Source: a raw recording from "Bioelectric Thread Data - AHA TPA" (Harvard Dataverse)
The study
The authors make fibrin threads seeded with human iPSC-derived cardiomyocytes (WTC-GCaMP6f line), meant to carry excitation between pieces of heart tissue. The collection maps threads in vitro and sutured into a perfused rat heart.

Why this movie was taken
It is one of several repeated trials, paced and unpaced, on a single preparation at day 2 of coupling, so trials are not independent. Two linear engineered heart tissues (upright bars) are bridged by a thread (crossbar); the left tissue is stimulated. Left panel: raw fluorescence, recorded as the voltage dye di-4-ANEPPS. Right panel: -dF/F, 0-5%, black-purple-orange-pale yellow; bright = depolarised. The trigger gives 4 pulses, at 0.29, 2.29, 4.29 and 6.29 s; a stimulus does not imply a response. 409 frames of 20 ms, each averaged from 1 ms frames, cover the whole 8.18 s, so faster timing is lost. Change is against a running 2 s baseline, lightly smoothed and damped in dim areas. Motion is uncorrected: flicker at edges may be movement, and glow beside tissue scattered light. Use of a contraction blocker is not recorded; pixel size is unknown.

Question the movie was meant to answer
When the left tissue is paced at 0.5 Hz, which parts of the preparation change in voltage signal, and when relative to each stimulus?

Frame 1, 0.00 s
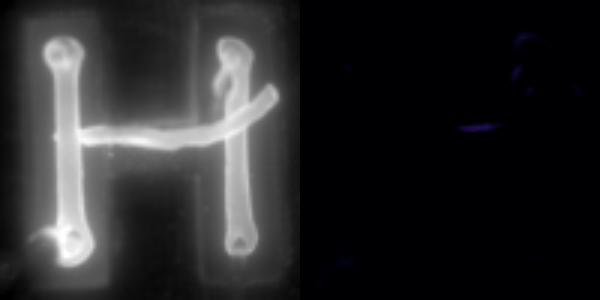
Two strips of engineered human heart tissue lie parallel, joined by a fibrin thread seeded with iPSC-derived cardiomyocytes that meets the left tissue and crosses the right one, its free end projecting beyond. In coupled cardiac muscle, a stimulus opens sodium channels, and current passing through gap junctions brings neighbouring cells to threshold, so excitation spreads as a wave; calcium entry sustains the plateau and triggers contraction, and potassium currents then repolarise the cells. Fibrin itself cannot regenerate an impulse, so active conduction across the gap would need a continuous chain of excitable cells and working junctions at both contacts. After only two days, those junctions may be sparse or immature. Pacing the left tissue at 0.5 Hz will test whether it captures, and whether thread and right tissue follow each stimulus at a consistent delay or beat on their own rhythm.

The first pulse is still 0.29 s away, and both tissues look largely quiescent: neither bar shows depolarisation along its length. The only clear di-4-ANEPPS change is a weak sliver along the thread's upper edge before it reaches the right tissue, with fainter traces around that tissue's upper end. Confined to margins, these probably reflect slight movement, although weak spontaneous activity cannot be excluded from one frame.

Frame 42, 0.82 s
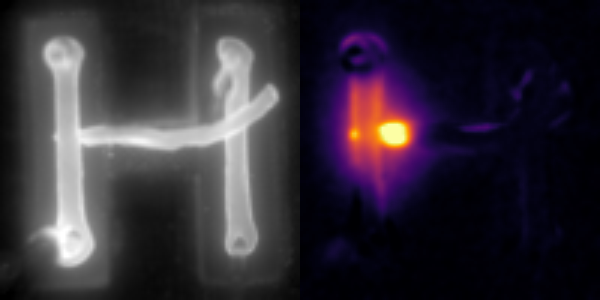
The first pulse captures the left tissue: by about 0.35 s, some 60 ms after the stimulus, depolarisation has appeared at the outer side of its lower end, then it travels up the bar, reaching the thread contact by about 0.68 s and the upper shaft by 0.82 s. This ordered spread fits regenerative conduction from cell to cell, probably through sodium current and gap junctions. The lower end has largely lost its signal by 0.82 s while the upper shaft is still depolarised, so repolarisation follows in the same direction.

The thread fires next. Its base stays dim until about 0.72 s, roughly 80–110 ms after the muscle around it should have fired, then depolarises abruptly, and by 0.82 s the front is entering the gap. That delay suggests a weak or heavily loaded contact. Contraction draws the base very slightly downward just before, but too little to explain so abrupt and advancing a signal. A small spot on the tissue's opposite edge brightens at about the same time. No signal has yet reached the rest of the thread or the right tissue. The mid-thread sliver was present before the pulse and persists, so it is not a response.

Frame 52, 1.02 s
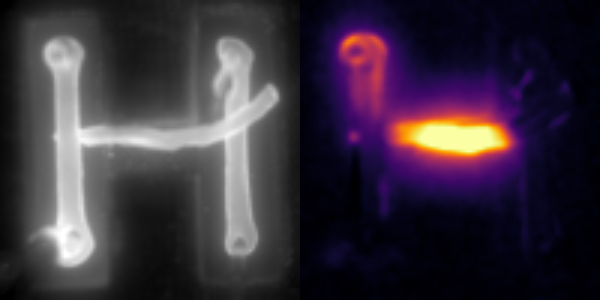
The thread is conducting. By 1.02 s the depolarised front has almost reached the margin of the right tissue, about 290 ms after it left the thread's base, and it has kept a fairly even pace without an obvious stall. An orderly front followed by recovery at the base from about 0.96 s points to thread cardiomyocytes regenerating the impulse in sequence, probably through sodium current and gap junctions, because passive spread would fade with distance. The thread's stronger signal need not mean a larger action potential, since dye loading and background also affect -dF/F.

In the left tissue, excitation reaches the upper end by about 0.92 s while the shaft near the thread contact repolarises. About 730 ms after the stimulus, the right tissue itself shows no clear depolarisation. Whether the wave crosses this second contact, where immature junctions or insufficient current could block it, remains open.

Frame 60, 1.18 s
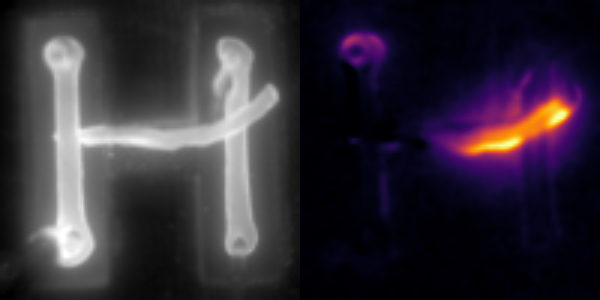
The impulse carries on through the thread, crossing over the right tissue and approaching the thread's free end at 1.18 s, about 0.89 s after the stimulus. The thread cells therefore keep conducting beyond the contact. Recovery follows from the base, and by 1.18 s the half nearest the left tissue has largely lost its signal, as expected when potassium currents repolarise cells in the order they fired.

The front is weaker over the right tissue than across the gap and about a quarter slower. That tissue may be drawing current through junctions as an electrical load, but fewer or less coupled cells, or weaker dye signal, could look the same. The thread's lower edge stays brighter near the contact, probably because the thread is shifting slightly upward.

The right tissue still shows no depolarisation wave: glow above the crossing and faint lines along its margins fit scattered light or movement, although weak local activation is possible. Lying across it is not proof of coupling. The left tissue's upper end is now repolarising too.

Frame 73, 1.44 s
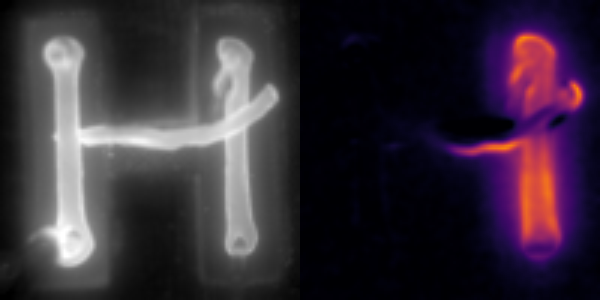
The right tissue now fires, completing a path from the paced tissue through the thread. Depolarisation appears on both sides of the thread crossing by about 1.26 s, roughly 0.97 s after the stimulus, then spreads both ways, reaching the upper end by about 1.40 s and nearly the lower end by 1.44 s. This origin supports thread-to-tissue coupling, probably through gap junctions, although one beat cannot exclude a coincident spontaneous focus there.

The thread front met this tissue's margin about 200 ms before the flanking muscle fired, but most of that is travel: the front needs about 65 ms to reach the middle of the crossing, and the two muscle waves, traced back, meet there at about 1.18 s, only some 60 ms after the thread cells above fired. The contact itself may therefore cost tens of milliseconds, which sparse junctions or a small source charging a larger tissue could explain; the start lies hidden beneath the bright thread.

Thread cells over the crossing have largely repolarised, while the free end, which fired last, is still recovering. The bright lower edge paired with a dark upper edge points to upward thread displacement, probably contraction.

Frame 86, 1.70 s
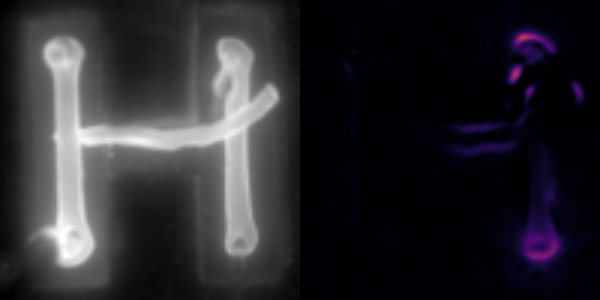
The right tissue finishes its beat and repolarises outward from the thread crossing, the same order in which it fired. Its lower end is fully depolarised by about 1.48–1.52 s. Muscle beside the crossing is already fading by then and is largely dark by 1.56–1.62 s, while the lower end still holds signal at 1.70 s. Cells near the crossing therefore stay depolarised for roughly 300 ms, after which potassium currents probably restore rest. This matching recovery strengthens the case that the beat began at the thread contact, though a local spontaneous focus would recover the same way.

The crescent at the upper end, nearby spots and a rim at the thread tip dim in place. They outlast repolarisation of the muscle and thread around them, so by now they are probably residual contraction. The thread's dark upper margin disappears as its lower edge fades, consistent with relaxation. No return wave enters the thread or left tissue.

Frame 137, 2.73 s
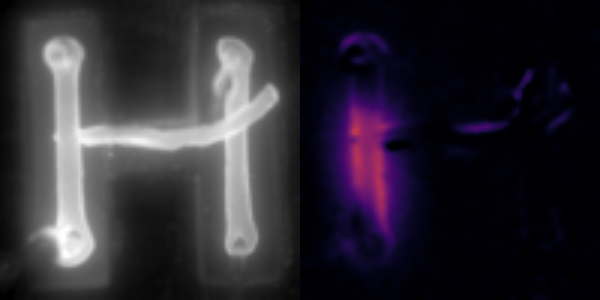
The second pulse captures the left tissue again, and the wave repeats its course. First the right tissue finishes repolarising, with its lower end nearly dark by 1.88 s. All the muscle then rests, with no extra beat before the 2.29 s stimulus. By about 2.35 s, some 60 ms after it, depolarisation appears at the left tissue's lower end. It climbs most of the lower shaft by 2.57 s and is just beyond the thread contact by 2.73 s. This close match to the first beat supports stimulus-locked capture. Recovery starts behind the front and is uneven: one side of the lower shaft is already dark while the side facing the gap stays depolarised.

Contraction probably pulls the unexcited muscle toward the active lower shaft: paired bright and dark edges at the thread base and upper end, faint by 2.57 s, fit downward movement ahead of the wave. No conducted signal has entered the thread beyond its base. The right tissue is still quiet, so whether it follows at the earlier delay of about 0.97 s remains to be tested.

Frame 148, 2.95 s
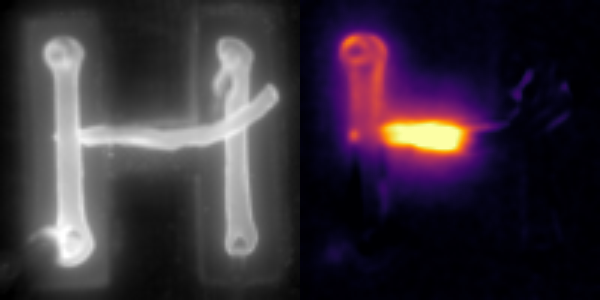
The thread captures again, so conduction out of the left tissue repeats on the second stimulus. Its base starts to depolarise steeply at about 2.75 s and is strongly depolarised by 2.81 s, about 520 ms after the pulse, within a few milliseconds of the first beat's timing. The muscle around the contact should have fired about 80–110 ms before the base, judging from the wave below and above it. Such a lag suggests limited coupling at this contact, or thread cells that are slow to reach threshold.

The thread front is a little over halfway across the gap by 2.95 s. It seems to speed up away from the base, as might happen once cells escape the slow start-up at the junction. The spot on the tissue's opposite edge rises with the thread rather than with the muscle around it, so it may be the thread's embedded end.

Meanwhile excitation reaches the left tissue's upper end by 2.91 s, about 620 ms after the pulse, as before, while the shaft below the contact repolarises. The right tissue remains quiet.

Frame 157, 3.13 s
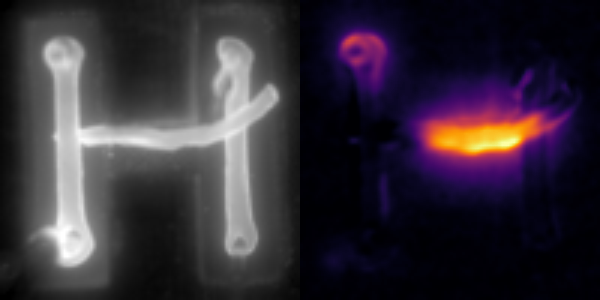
The impulse crosses the rest of the gap and starts over the right tissue, repeating the first beat's route. The thread front advances steadily to that tissue's margin by about 3.05 s, roughly 760 ms after the pulse and within about 10 ms of the first beat, then moves about a quarter more slowly and looks weaker over the crossing by 3.13 s. Slowing at the same place on two beats points to a fixed feature there, such as electrical loading through junctions or sparser thread cells, though local signal strength could contribute.

Recovery follows from the base, which is dark by 3.07 s, so thread cells there stay depolarised for roughly 300 ms. The distal thread has only begun to decline, losing about a tenth of its signal by 3.13 s, as might happen early in a sloping plateau. Its lower edge stays brighter, which favours some movement as well.

The left tissue's shaft has largely repolarised, leaving its upper end depolarised. The right tissue shows no wave yet; the first beat's delay predicts firing near 3.26 s.

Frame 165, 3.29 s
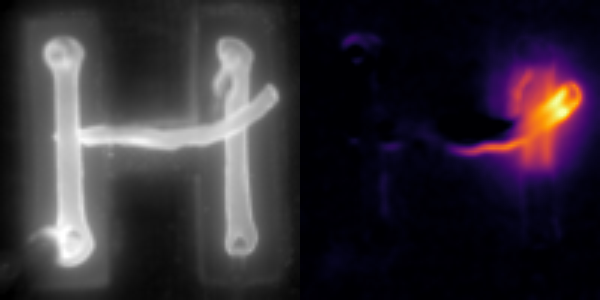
The right tissue fires on schedule, so the paced beat has completed the whole route a second time. Depolarisation appears on both sides of the thread crossing by about 3.27 s, roughly 0.98 s after the stimulus (0.97 s before), and is spreading up and down the bar by 3.29 s. The same delay and origin on two beats make a coincident spontaneous focus much less likely and favour thread-to-tissue coupling, probably through gap junctions.

The thread's free end fires by about 3.21 s, and the muscle flanking the crossing follows some 20–50 ms later. Since the two muscle waves trace back to the middle of the crossing at about 3.18 s, the muscle probably starts beneath the thread before the free end fires. Thread cells above that point fired only about 55 ms earlier, so they may need to inject current together before the larger muscle reaches threshold.

Thread cells in the gap repolarise from the left. The dark upper edge paired with the bright lower edge is visible by 3.21 s, before the right tissue clearly fires, so contraction of the thread itself or the left tissue probably starts this displacement. The left tissue is nearly at rest.

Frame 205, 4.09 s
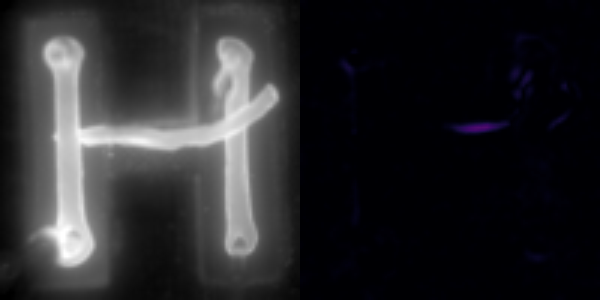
The right tissue completes its second beat and recovers in the order it fired, as in the first. Depolarisation reaches its upper end by about 3.41 s and its lower end by about 3.47 s. Muscle beside the crossing has lost about half its signal by 3.55 s, and only the lower end still holds clear signal at 3.69 s. By 3.83 s the tissue is essentially at rest, probably after potassium currents end the action potentials. No wave re-enters the thread or left tissue, and no extra beat appears, so this activity is explained by the stimulus alone.

The thread's dark upper and bright lower edges persist until 3.55 s, then vanish by 3.69 s as the right tissue repolarises, so its contraction probably helps hold the displacement. The upper-edge sliver then returns with the opposite sign. It is probably the relaxed thread compared with a baseline that includes contraction, which makes spontaneous activity there unlikely. Spots near the right tissue's upper end fade slowly, consistent with relaxation outlasting repolarisation. The third pulse is 0.20 s away.

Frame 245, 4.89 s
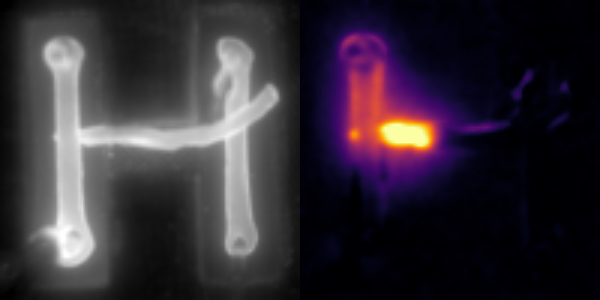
The third pulse captures the left tissue, and the impulse is already entering the thread. All the muscle is at rest until the stimulus. By 4.35 s, about 60 ms after it, depolarisation starts as a small focus on the outer side of the left tissue's lower end, probably close to the electrode. Cells on that outer side lead the front at 4.49 s and repolarise first by 4.75 s, so the uneven recovery on the second beat probably reflects firing order, with the gap-facing side excited later; in the lower shaft the two sides differ by about 80 ms.

The wave passes the thread contact by 4.75 s and reaches the upper end by 4.89 s, while the lower shaft recovers. At 4.75 s the thread base shows little more than the paired edges of downward pull by contracting muscle; by 4.89 s, 600 ms after the pulse, thread cells have fired about a third of the way across the gap, consistent with the second beat's timing. The right tissue is quiet; earlier delays predict firing near 5.27 s.

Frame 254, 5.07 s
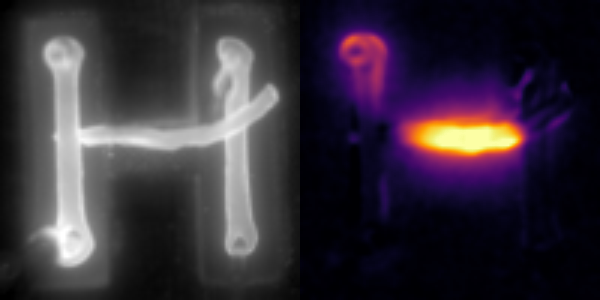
The thread carries the third impulse across the rest of the gap. Its front advances at a nearly even pace to the right tissue's margin by about 5.05–5.07 s, 760–780 ms after the stimulus (about 760 ms on the second beat). It then appears to slow at the margin, where it slowed before, though two frames are too few to measure this.

Repolarisation follows from the base, which dims from about 4.97 s and is dark by 5.07 s. The front crosses the gap in roughly one action potential's duration, so most of the bridge is depolarised at once; those cells are probably refractory, which would keep the impulse from turning back. The spot on the left tissue's opposite edge fades over the same interval, compatible with an embedded thread end.

The left tissue's upper end peaks near 4.95 s, while its shaft repolarises upward. Faint paired streaks strengthen over the crossing from 5.01 s, before the front arrives, so contraction elsewhere probably shifts the thread. The right tissue remains quiet.

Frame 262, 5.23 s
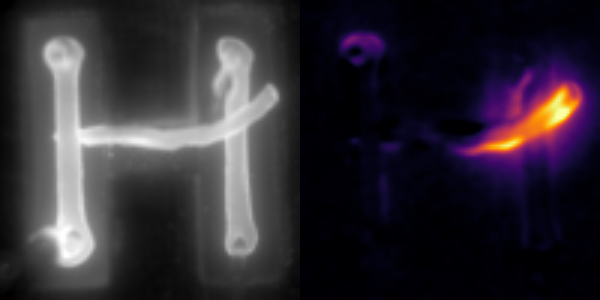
The third impulse crosses the right tissue inside the thread and reaches the free end by about 5.21 s, some 920 ms after the stimulus and within a few milliseconds of the second beat. The front never halts: it runs about a quarter slower over the middle of the crossing than across the gap, then recovers its pace toward the tip. The signal is weaker over the crossing than at the tip, so slowing and weak signal coincide where thread and muscle overlap. Electrical loading through junctions could cause both, and a tip with nothing beyond it to charge may fire more easily, though local dye or cell density could also shape the signal.

Behind the front, the gap thread recovers from the left in a graded way, its middle fading before its distal end. By 5.21 s its upper edge darkens while the lower stays bright, so contraction shifts the thread here too.

The right tissue shows no spreading wave along the bar yet, but signal beside the crossing is rising by 5.23 s, which may combine scattered light and movement with its earliest activation. The left tissue's upper end has nearly repolarised.

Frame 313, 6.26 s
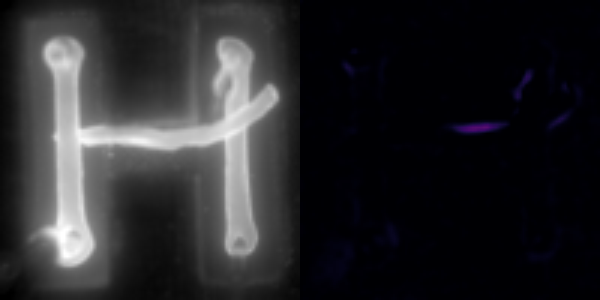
The right tissue completes its third stimulus-locked beat, so paced excitation has reached it through the thread three times out of three. By 5.41 s, 1.12 s after the stimulus, depolarisation fills the tissue's upper part and is approaching its lower end, matching earlier beats. By 5.57 s muscle on both sides of the crossing has faded while both ends remain depolarised, the recovery order expected if firing again began at the contact.

No wave returns along the thread. Its cells over the crossing were still depolarised at 5.23 s, as the right tissue was beginning to fire, so their refractoriness probably blocks re-entry.

By 5.73 s mainly the lower end still holds voltage signal, and by 5.91 s the muscle is essentially at rest. The thread's bright lower edge fades and the upper sliver returns as the tissue repolarises, again fitting relaxation. Spots near the upper end and thread tip fade in place until about 6.09 s, probably slower mechanical recovery. No extra beat precedes the fourth pulse, now 0.03 s away.

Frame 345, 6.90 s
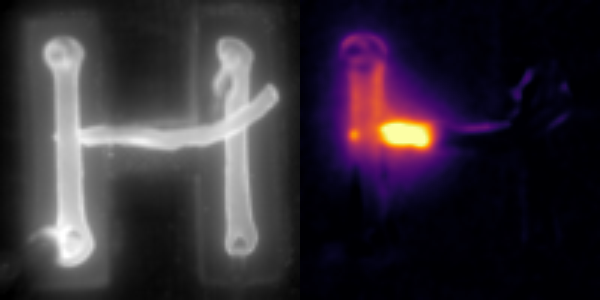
The fourth pulse captures the left tissue and excitation is again entering the thread, so both have followed all four stimuli. Depolarisation starts as the same small lower-end focus by 6.36 s, about 70 ms after the pulse, leads on the outer side at 6.48 s and reaches the thread contact by about 6.68 s. The outer side again repolarises first. At 0.5 Hz each left-tissue cell rests for roughly 1.6 s between action potentials, probably long enough for sodium channels to recover fully, which would explain the steady timing.

Thread cells at the base have fired by 6.80 s, 510 ms after the pulse, while the tissue around the contact is still depolarised and can keep supplying current. By 6.90 s they have fired about a third of the way across, as on the third beat at 600 ms. Paired edges at the thread base and the tissue's upper end precede the front, again fitting contractile pull.

The right tissue is quiet; earlier beats predict firing near 7.27 s.

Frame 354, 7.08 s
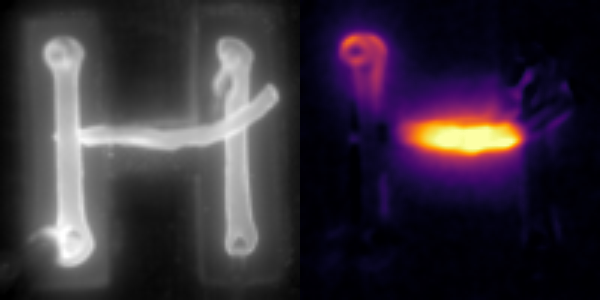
The thread carries the fourth impulse across the gap, so its cells have conducted on every paced beat. The front reaches the right tissue's margin by about 7.06–7.08 s, roughly 770 ms after the stimulus and within a few milliseconds of the third beat. It covers most of the gap steadily, then slows slightly as it meets the margin, as on earlier beats.

The thread's wave has an abrupt front and a graded tail. This fits cells depolarising quickly, probably through sodium current, and repolarising more slowly as potassium currents take over. Its base starts fading by 6.98 s and is dark by 7.08 s, giving action potentials there of somewhat under 300 ms. The left tissue around the contact and the spot on its opposite edge fade over the same interval; only its upper end is still clearly depolarised.

Paired streaks strengthen over the crossing from about 7.02 s, ahead of the front, again suggesting contractile pull. The right tissue is still quiet.

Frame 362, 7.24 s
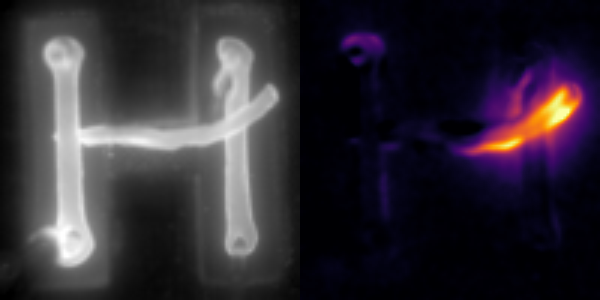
The fourth impulse passes inside the thread over the right tissue and reaches the free end by about 7.22 s, some 920–930 ms after the stimulus and within a few milliseconds of the third beat. The front slows by about a quarter over the crossing but keeps moving, taking roughly 160 ms from that tissue's margin to the tip. Slowing here on repeated beats makes a fixed feature likely, such as current draining into the muscle or sparse, weakly coupled cells.

As the front enters the crossing, between 7.10 and 7.14 s, the gap thread behind it declines in a graded way, most toward the left and only slightly near the right tissue, as expected of sequential repolarisation. Contraction is also acting: by 7.22 s the upper edge is dark while the lower stays bright, and the thread is displaced upward.

At 7.24 s signal on both sides of the crossing is rising. Some is scatter or movement, but the right tissue is probably beginning to fire, though no wave yet spreads along its bar. The left tissue's upper end has nearly repolarised.

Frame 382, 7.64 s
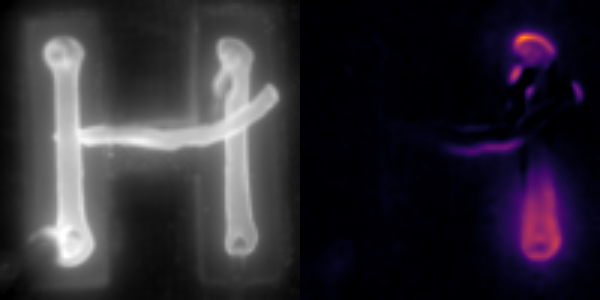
The right tissue fires for the fourth time, so all four stimuli reach it through the thread. By 7.30 s, at most 1.01 s after the pulse (0.97–0.98 s on the first two beats), depolarisation flanks the crossing. The front descends steadily, nearing the lower end by 7.44 s and filling it by 7.50 s; the upper end is depolarised by then too. Its speed is roughly that of the thread's wave across the gap, so once triggered, this muscle conducts about as well as the thread. Traced back at that speed, the two muscle waves start together in the middle of the crossing at about 7.19 s, some 60 ms after the thread cells there fired, so the contact itself adds only a modest delay.

Recovery follows the firing order. Thread over the crossing is dim by 7.44 s, muscle just below by 7.58 s, a little over 300 ms after firing, while the lower end still holds signal at 7.64 s. The dark upper thread edge widens as the tissue activates, then shrinks by 7.64 s, consistent with contraction and relaxation. The upper-end crescent and tip rim fade in place, probably residual movement. No wave returns along the thread.

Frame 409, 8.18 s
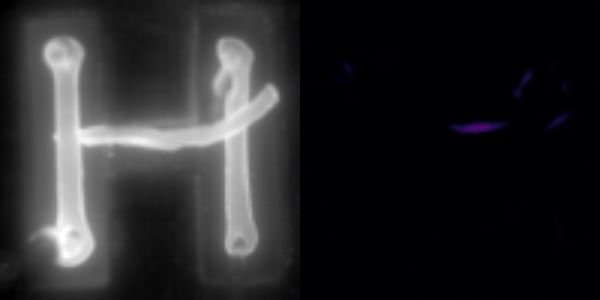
The right tissue ends its fourth beat and all the muscle returns to rest. Its lower end, the last part to fire at about 7.45 s, has lost most of its voltage signal by 7.74 s. Its cells stay depolarised for roughly 250–270 ms at half-height, somewhat less than the 315 ms or so near the crossing. Recovery still follows firing order, probably through potassium currents, but it travels along the bar faster than activation did; movement may add to this difference.

Relaxation lags behind: a thin rim at the lower end and the upper-end crescent fade in place until about 8.00 s. The thread's bright lower edge disappears by 7.82 s as the upper sliver returns and then holds steady, as expected of a resting position rather than an electrical event.

No return wave or extra beat appears. Across four stimuli, excitation ran from left tissue through thread to right tissue every time, with muscle beside the crossing firing about 0.95–1.0 s after each pulse. That consistency strongly supports functional coupling at 0.5 Hz in this one preparation. Most of the delay is travel through the left tissue and thread, with roughly 80–110 ms at the first contact and about 60 ms at the second; whether weak junctions or electrical loading causes these remains unresolved.

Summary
Excitable human cardiomyocytes in two tissues and a bridging thread carried each stimulus as one relay. After each pulse (0.29, 2.29, 4.29, 6.29 s), the left tissue depolarised at its lower outer edge within about 60 ms, and the wave climbed to its upper end by about 620 ms. The thread base fired near 450–480 ms. Its front crossed the gap in about 290 ms, reached the right tissue's margin at 745–770 ms, slowed modestly over the crossing, then reached the free end at roughly 910–930 ms. Muscle beside the crossing fired at about 0.95–0.97 s, the wave spread both ways, and the tissue was nearly at rest by about 1.5 s. This order fits regeneration by sodium current, spread through gap junctions and repolarisation by potassium currents, though the movie shows only voltage signal. Cells stayed depolarised roughly 250–350 ms. Paired bright and dark edges, and rims outlasting repolarisation (1.70 s), are probably contraction. No return wave or extra beat appeared.

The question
Largely yes: left tissue, thread and right tissue each changed voltage signal after all four stimuli, in that order and at the delays above. Left capture is clear at 2.57 and 6.48 s; thread conduction at 1.02, 2.95, 5.07 and 7.08 s; right firing at 1.44, 3.29, 5.41 and 7.30–7.44 s. Recovery appears at 1.70 s and rest at 4.09, 6.26 and 8.18 s, where the remaining thread sliver is probably positional. The answer is partial where bright thread overlies the right tissue, because its first activation is hidden, and where movement adds signal. In one unpaced trial of this preparation the left tissue beat by itself, irregularly, and the thread and right tissue followed each beat, which argues against coincident right-tissue beating. These trials share one preparation and cannot show how reliable coupling is elsewhere.

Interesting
1. Neither contact holds the wave up for long. The thread base fired roughly 80–110 ms after the muscle around it. At the second contact, the two right-tissue waves traced back to mid-crossing about 60 ms after the thread cells above fired; the roughly 200 ms between the front reaching the margin and flanking muscle firing is mostly travel. I am fairly confident that the second contact is not the main bottleneck, less so of exact delays, since both starts are hidden or overlaid. In hiPSC atrial-like monolayers, narrow-to-wide transitions delay or block conduction at high pacing rates (PMC6610482), so loading remains possible. Use microelectrodes at both contacts and stain connexin-43.

2. Timing was very stable: thread-base, free-end and right-tissue firing drifted later by only about 5–15 ms over four beats. In a 1 Hz trial of the same preparation all beats still crossed, but flanking right muscle fired about 1.24 s after each pulse and the thread conducted more slowly. Conduction therefore seems rate-dependent, perhaps through incomplete recovery of excitability, though other differences between trials could contribute. Re-measure from the 1 ms data with stepped rates.

3. The thread base is drawn slightly downward before it fires, and the distal thread shifts upward before the right tissue clearly fires, so paced muscle or the thread itself probably pulls on the bridge. This is moderately sure. Stretch could alter conduction; compare delays with and without blebbistatin, tracking motion.

